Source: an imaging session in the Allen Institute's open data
# A motor cortex neuron that earned 186 rewards without bursting more

One neuron in a mouse's motor cortex was given control of a water spout. The brighter its calcium signal, the faster the spout came. Over 38 minutes the experimenter made the job steadily harder, and the mouse still collected water on 186 of 205 trials. That looks like a brain learning to drive a single cell. Yet during trials the cell rose no further above its baseline at the end than at the start. What kept the rewards coming was a rise of about 9% in that baseline glow, about half of it shared with its neighbours.

The spout therefore crept in without needing large bursts, and the session shows what upper motor cortex does while an animal waits for an approaching reward. The cells jumped at the start tone, fell quiet, and then burst more and more readily as the spout neared. Some of their strongest activity came on the few occasions when the mouse licked and found nothing.

## The circuit and the task

Layer 2/3 of motor cortex receives input from sensory cortex and thalamus, is richly connected within itself, and feeds the deeper neurons that send commands to the brainstem and spinal cord. A brain–computer interface tests how finely this network can be steered, because the experimenter decides which cell matters. In the published version of this task, the chosen neuron's activity roughly doubled within 40 trials while most neighbours changed little, and brief bursts moved the spout most of the way in the last second (Daie and colleagues, 2026, bioRxiv preprint).

Here a thirsty, 15-week-old male mouse was imaged 150 micrometres deep in primary motor cortex, at 58 frames per second. Twenty-seven hand-picked cells could be followed: the chosen cell and 26 neighbours. Their cell types, the calcium indicator and the mouse's earlier training are not recorded. The mouse carried a gene for the gene-editing enzyme Cas9, but no editing is documented.

After 103 seconds with no task, the trials began. Each opened with a tone and the spout 7 mm from its drinking position. The spout advanced whenever the chosen cell's fluorescence exceeded a fixed threshold. If it arrived within 10 seconds, a lick released water. The next tone came about four seconds later, once the chosen cell was quiet and the spout had withdrawn. Licks registered only when the tongue touched the spout, which it did only over the last millimetre or so.

Activity below is given as a percentage above each cell's slowly varying baseline, and differences as percentage points. All measurements come from this one session. The mechanisms offered are interpretations.

## The chosen cell kept up without bursting more

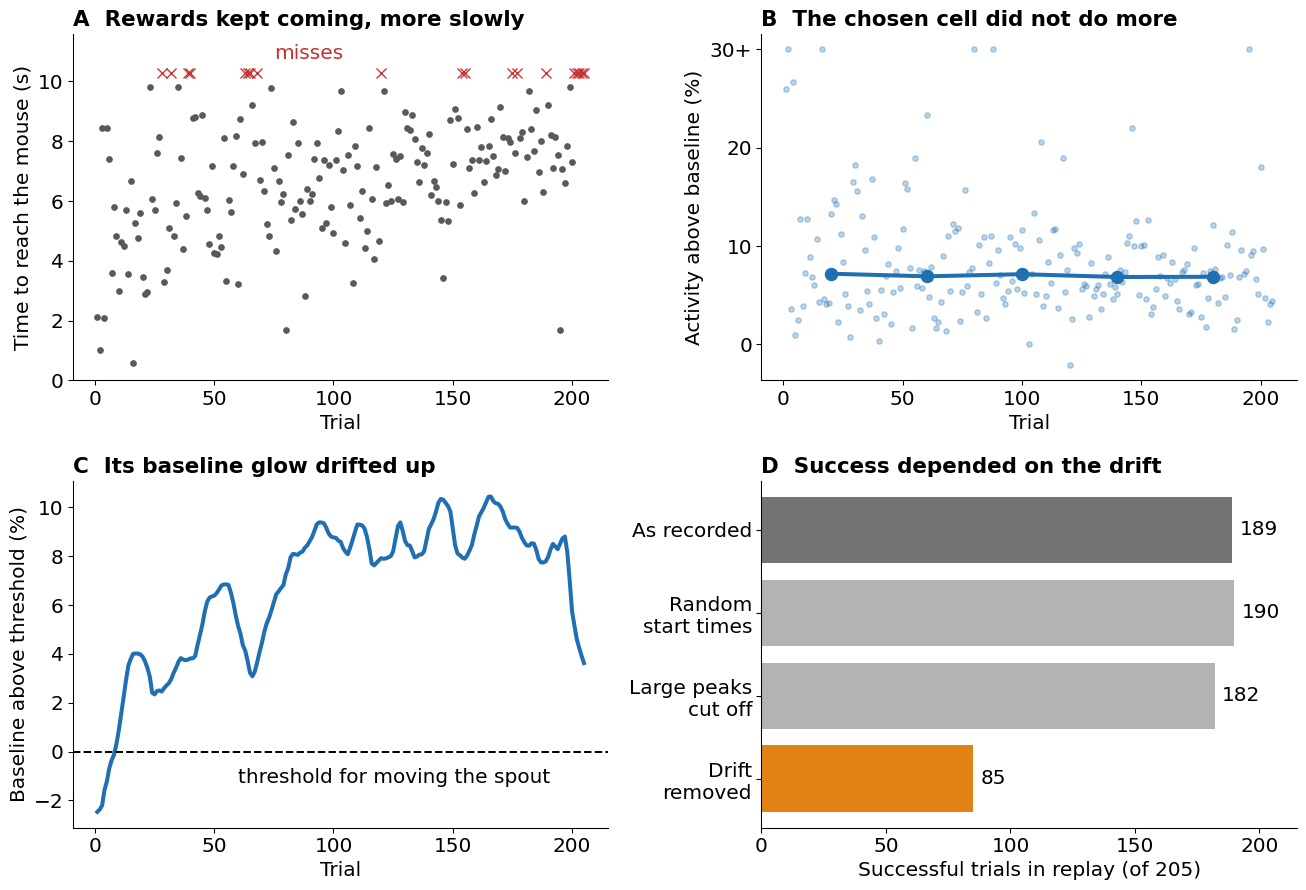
The experimenter turned down the spout's sensitivity seven times. By trial 152 the journey needed 2.6 times as much above-threshold signal as at first. The median trial lengthened from 4.6 to 7.9 seconds, but the mouse still won 44 of the next 50. It lost the last five trials, four of them after a final step to 3.5 times.

The chosen cell did not answer these demands with larger responses. It averaged 7.2% above baseline in the first 40 trials and 6.9% in trials 161 to 200. Its large calcium transients, those exceeding 50%, became rarer: 6.4 per minute before the task, 4.9 in the first six minutes and 1.7 in the last six. The spout covered only 1.6 of its 7 mm in the final second of a typical success.

The baseline itself had moved. It began at about the threshold and by trial 85 had climbed some 9% above it, so that even an idle cell pushed the spout forward. Replaying the cell's signal through the task's rule gives 189 successes, close to the real 186. Starting the replayed trials at random moments gives 190, so the cell's timing relative to the tone brought no advantage. Cutting off every peak above 15% still gives 182. Removing the baseline rise leaves 85, or between 80 and 102 depending on how baseline is defined, although at the opening sensitivity every trial would have succeeded without it.

The cell's ordinary small fluctuations were needed too: baseline and measurement noise alone supplied 58% of the push but would have finished only about 20 trials. The closing run of misses came as the baseline sagged back to 3 or 4% above threshold, and in replay the last four fail even without the final step.

A learned increase in steady firing could look like a rising baseline, and cannot be excluded. However, the typical neighbour brightened by 5% with a similar time course (correlation 0.83). Individual cells ranged from 10% dimmer to 37% brighter, and six gained more than the chosen cell. That pattern fits a slow shift of the tissue relative to the focal plane. A plausible reason why the bursts never grew is that reward depended so little on them that there was little to reinforce. The feedback was also imperfect, with brief freezes of the control signal taking up about a tenth of trial time.

## The tone jolts the network, which then goes quiet

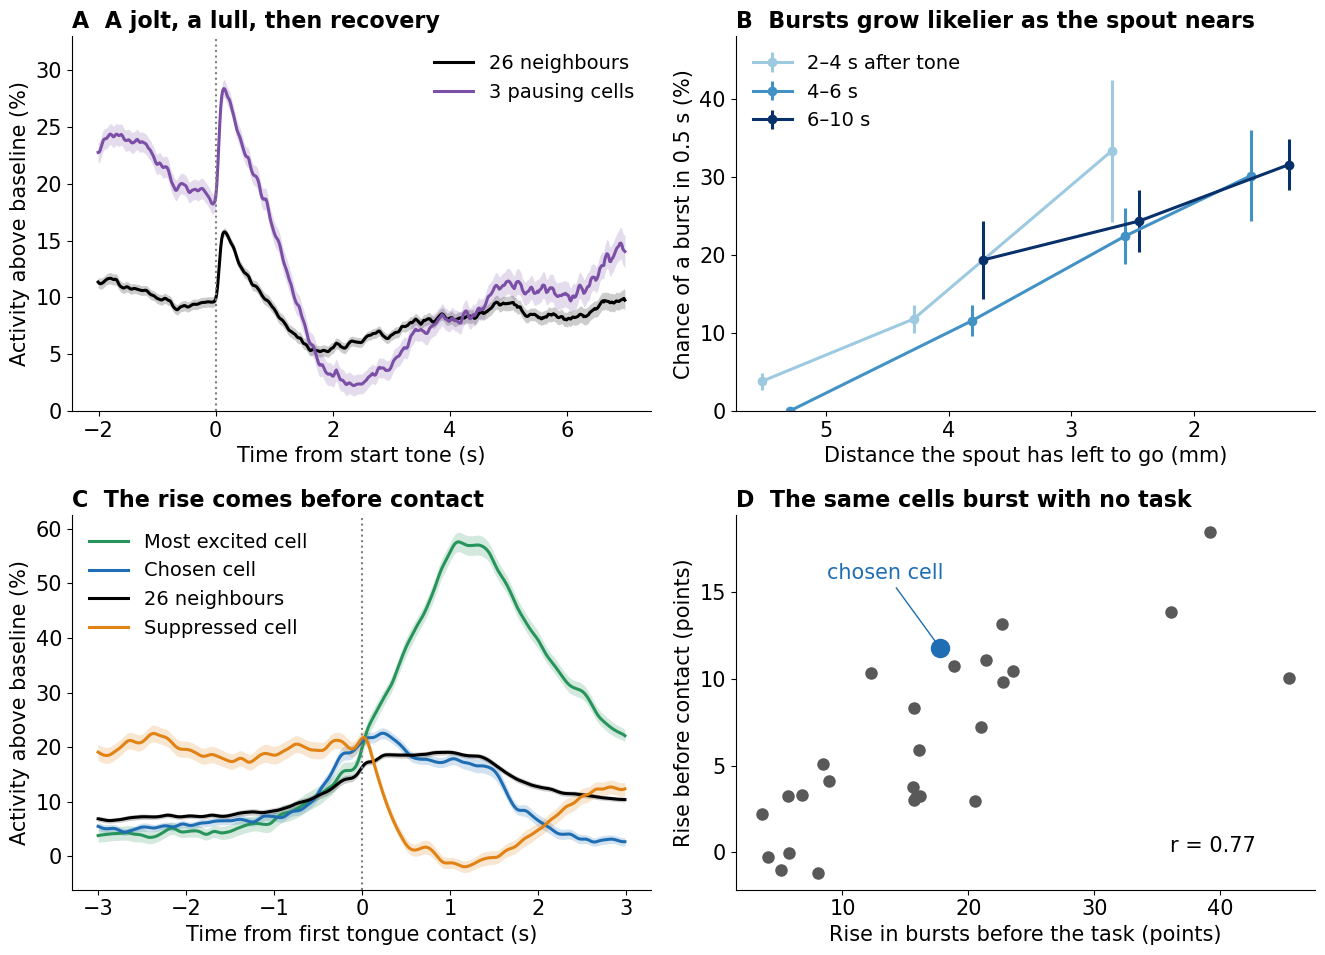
The start tone raised the signal in 26 of the 27 cells, by 5.3 points on average (panel A). The response was under way within 50 milliseconds and peaked at about 120. It did not wear off, measuring 5.6 points in the first 50 trials and 5.3 in the last 50. The spout began to move at almost the same moment, but its rapid withdrawal, just before each tone, caused no such rise. So fast and broad a response suggests a shared alerting input, or a small startle. Some of its breadth may come from the mesh of axons and dendrites around each cell, whose light is mixed into these signals.

Two seconds into the trial, when activity would have been useful, the network was at its quietest. The neighbours had dropped from 9.5% before the tone to 5.9%, and 12 cells were reliably below their earlier level.

Three cells paused most sharply, and account for about half of that drop. They stayed active through the gap between trials, averaging 20% just before the tone, and sank to 4% two seconds after it. They did the same after failed trials, falling from 23% to 2%, so their activity was not an afterglow of water. Nor did it simply mark the gap. They climbed again as the spout neared, reaching 19% just before the tongue touched it, and on misses with no contact they were as active before time ran out as after (16% and 17%). These pausing cells may follow the nearness of the spout, or movements that stop as the mouse settles to wait.

Daie and colleagues found that neurons active before the trial were the ones whose connections changed most with learning. Here, the level these three reached did not predict the chosen cell's activity early in the coming trial (correlation 0.06).

## Bursts grow likelier as the spout nears

From the lull, the cells returned to activity in shared bursts, counted here whenever the neighbours' average passed 15%. The chance that a quiet network would burst in the next half second was 4% during the first 2 mm of the spout's travel and 29% during the last 2 mm (panel B). Because the spout's speed varied, distance can be separated from elapsed time. Each millimetre multiplied the odds of a burst by 1.8 (95% interval 1.5 to 2.1). Each second of waiting, at a given distance, multiplied them by 0.9 (0.8 to 1.0), which is no detectable effect. Activity itself moves the spout, but a replayed spout that the mouse could not sense gave only 1.1 per millimetre.

Bursts close to the mouth were mostly preludes to tongue contact. Leaving out the last second before it cut the 29% to 11% and left no clear effect of distance. Twenty of the 27 cells rose before the tongue first touched the spout (panel C). The neighbours' rise was a quarter complete 0.8 seconds before contact and half complete at 0.4 seconds. It was present even at moments when the brain showed no sideways displacement. On 82% of successful trials the first contact came before the spout had finished its journey, so the rise may reflect licks that fell short as well as preparation.

The chosen cell joined in with a rise of 12 points, the fourth largest. Such a rise is easily mistaken for deliberate control. Any cell that drives a spout will tend to be active when the spout arrives, and trials replayed from random start times reproduce about half of this cell's rise before arrival. The remainder probably reflects a loop. The mouse senses the spout, perhaps with its whiskers, and gets ready to drink or starts to reach. That recruits the network, including the chosen cell, which pulls the spout in a little faster.

## The same ensemble bursts with no task at all

Before the first trial, the cells produced 15 sustained shared bursts in 103 seconds. The cells that rose most in bursts were largely the ones that later rose before tongue contact (correlation across cells 0.77, panel D) and during drinking (0.73). The resemblance to the tone response was weaker (0.45).

Pairs of cells that fluctuated together before the task also did so during it. The two patterns of pairwise coupling correlated at 0.80, and at 0.74 once the signal common to all cells was removed. Shuffling the cells' identities never gave more than 0.21. A uniform background glow therefore cannot explain the match, though light shared between nearby cells could contribute.

The chosen cell belonged to this ensemble from the outset. It followed its neighbours' average with a correlation of 0.61 before the task and 0.51 during it. Of its 118 large transients during the task, 100 fell inside shared bursts, which occupied only a quarter of the time. The task appears to have set the timing of an existing pattern of activity. That pattern could come from local connections or from a common input linked to movement. Fidgeting was not measured, so the early bursts need not have occurred in a still animal.

## Licking excites most cells and shuts one down

In the first second or so of drinking, 22 of the 27 cells were above their waiting level, the strongest by 50 points. The water itself added little that was immediate. The neighbours had already risen by the time the valve opened, and gained only 0.9 points in the following third of a second.

One cell did the opposite (panel C above). It was continuously active while the mouse waited, did not join the rise before contact, and fell by 20 points once the tongue touched the spout. The fall was half complete in 0.3 seconds, and a drop was seen on 89% of the trials examined. This same cell had the largest response to the tone and took little part in the bursts before the task. A reasonable guess is that it is driven during attentive waiting and is inhibited locally when the licking ensemble takes over.

Three other cells dimmed more slowly, by 6 to 18 points about two seconds after reward, and this is probably not inhibition. Their dimming trailed the network's activity by 1.2 to 1.6 seconds, both during the task and before it. The delay suits blood vessels widening after a burst and absorbing more light, an effect known to alter two-photon signals even from a fluorescent protein that does not sense activity (Yogesh and colleagues, 2025, eLife). Vessels were not measured here.

## A dry spout drives the network harder than water does

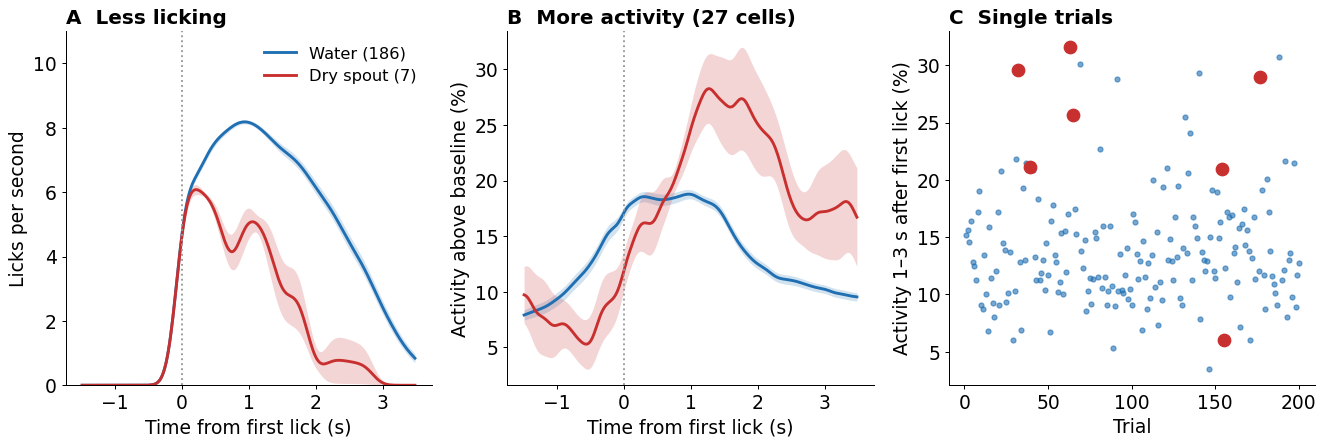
The 19 failures contained a natural experiment. On seven, time ran out with the spout only 0.1 to 0.5 mm short, and the mouse licked it repeatedly and got nothing. It made about 10 licks, against 20 when rewarded.

For the first half second the network was, if anything, less active than with water (15% against 18%). Then the two cases parted. With water, activity subsided while the mouse was still licking. Without water it climbed, averaging 23% between one and three seconds after the first lick, against 14% on rewarded trials. Six of the seven dry trials exceeded about 93% of rewarded ones. The seventh, which came straight after another dry trial, was among the quietest of the session. Twelve cells were individually more active than on nearby rewarded trials, and none was reliably less so. One reached 62% against its usual 23%. The chosen cell reached 21% against 9%, at a time when it could no longer move the spout.

Neither a long wait nor a short bout of licking accounts for this. The slowest successes gave about 14%, as did the successes with the fewest licks. Failure alone was not enough either: on the 11 misses where the spout stopped a millimetre or more short and was never touched, activity over the corresponding seconds after time ran out averaged just 8%.

The surge thus followed an action that failed to bring its usual result. It could be a signal of missing reward. It could equally reflect extra effort, such as stretching the tongue or shifting the body, and the brain did move somewhat more on dry trials (2.5 against 1.7 micrometres). With seven unplanned trials, this is a lead worth testing by withholding water on purpose.

## After 22 minutes, licking, neighbours and brain position shift together

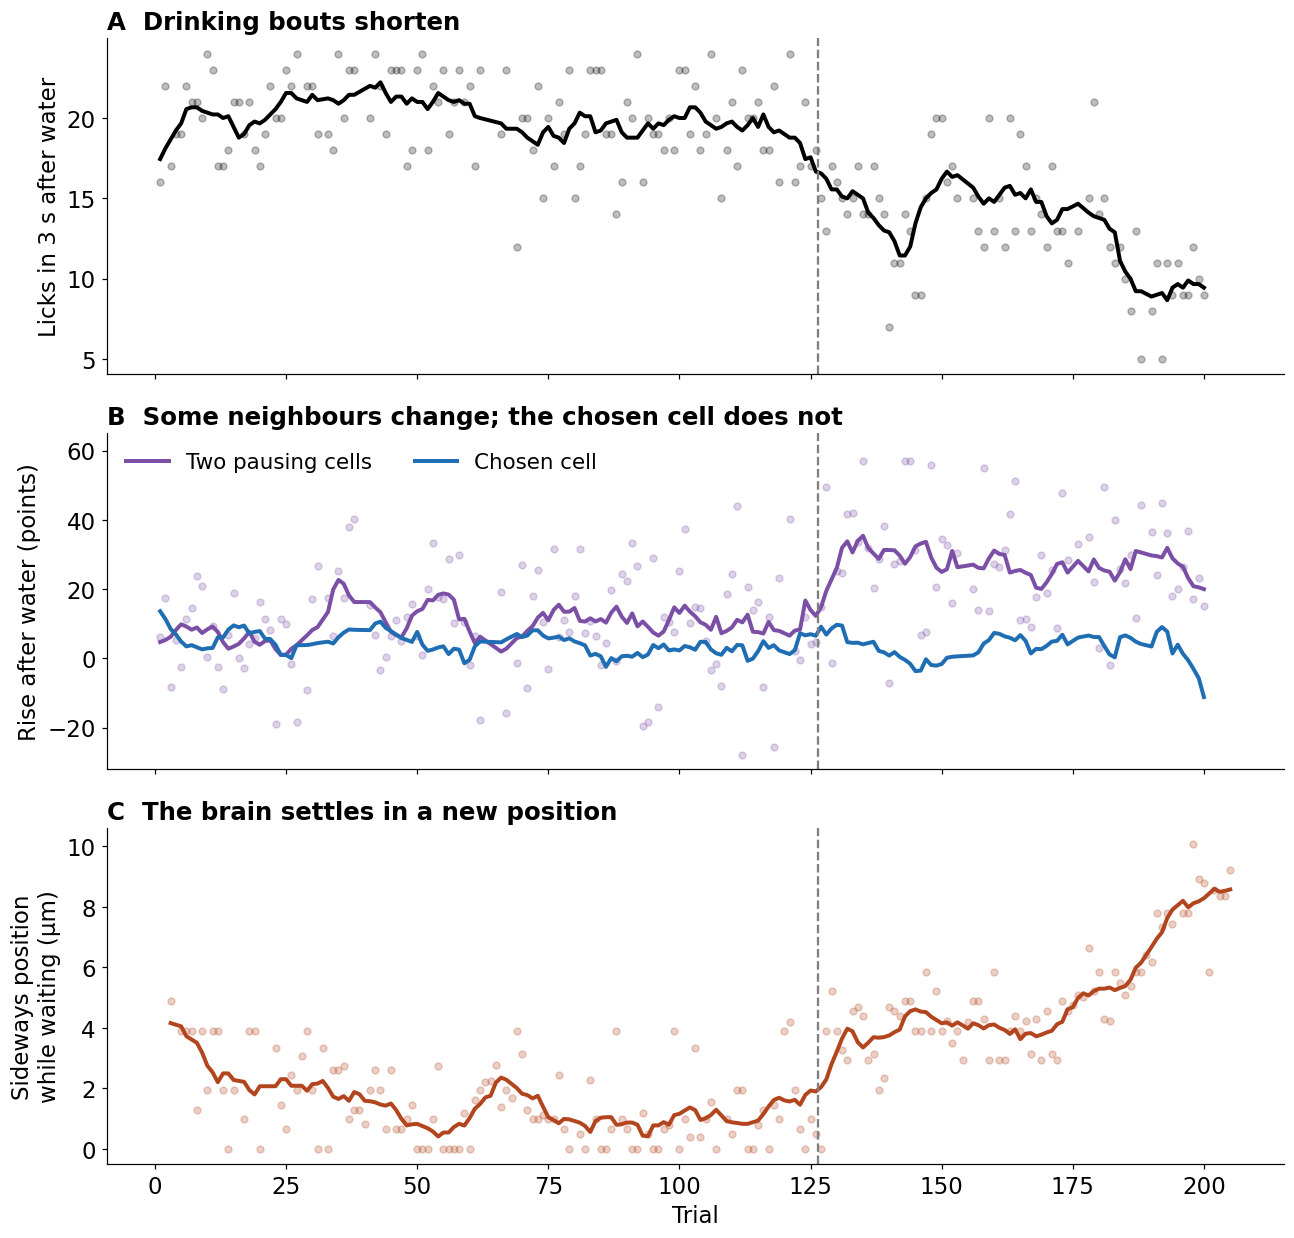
Around trial 127 the mouse began to cut its drinking short. Licks in the three seconds after water fell from 20 to 13, while their rhythm stayed at about eight per second. Within a few trials, two of the three pausing cells nearly tripled their rise from waiting to drinking, from 9 to 27 points. They became about 9% dimmer during the wait and 6% brighter after reward. In all, eight cells gained and four lost. The chosen cell's rise stayed put, at 3.6 points before and 3.7 after, and the most strongly excited drinking cell changed little.

The later trials were slower, but trials of matched length also showed the gain. Nor were the cells counting licks. Apart from the slow change they shared with the behaviour, their response was unrelated to the number of licks on a given trial (correlation −0.04).

The brain itself moved at the same point. Its resting position stepped about 3 micrometres sideways and never returned, then slid further near the end as drinking shortened again (panel C). It also lay stiller during the wait, with jolts of more than 3 micrometres falling from 29% of measurements to 10%. The cells that gained were largely those that, earlier in the session, had been brighter whenever the brain moved (correlation across cells 0.68).

The likeliest reading is that the mouse settled into a new posture, perhaps as its thirst faded or after the cut in spout sensitivity a few trials earlier. Movement-related cells would then fall quieter during a stiller wait. Displaced tissue also changes how bright a cell looks, so some or all of the change may be optical, and it is not evidence of learning.

## What the session suggests

This patch of layer 2/3 was closely engaged with the task. Its activity followed the tone, the nearness of the spout and the start of licking, and surged on six of the seven occasions when licking brought no water. How much of this reflects the mouse's movements is unknown. The one cell that determined reward behaved as an ordinary member of an ensemble that was there before the first trial. This does not show that the mouse could not have learned to single it out. It shows that a high success rate, tolerance of a harder task and a burst just before reward can all occur without any detectable growth in the chosen neuron's activity above its baseline.

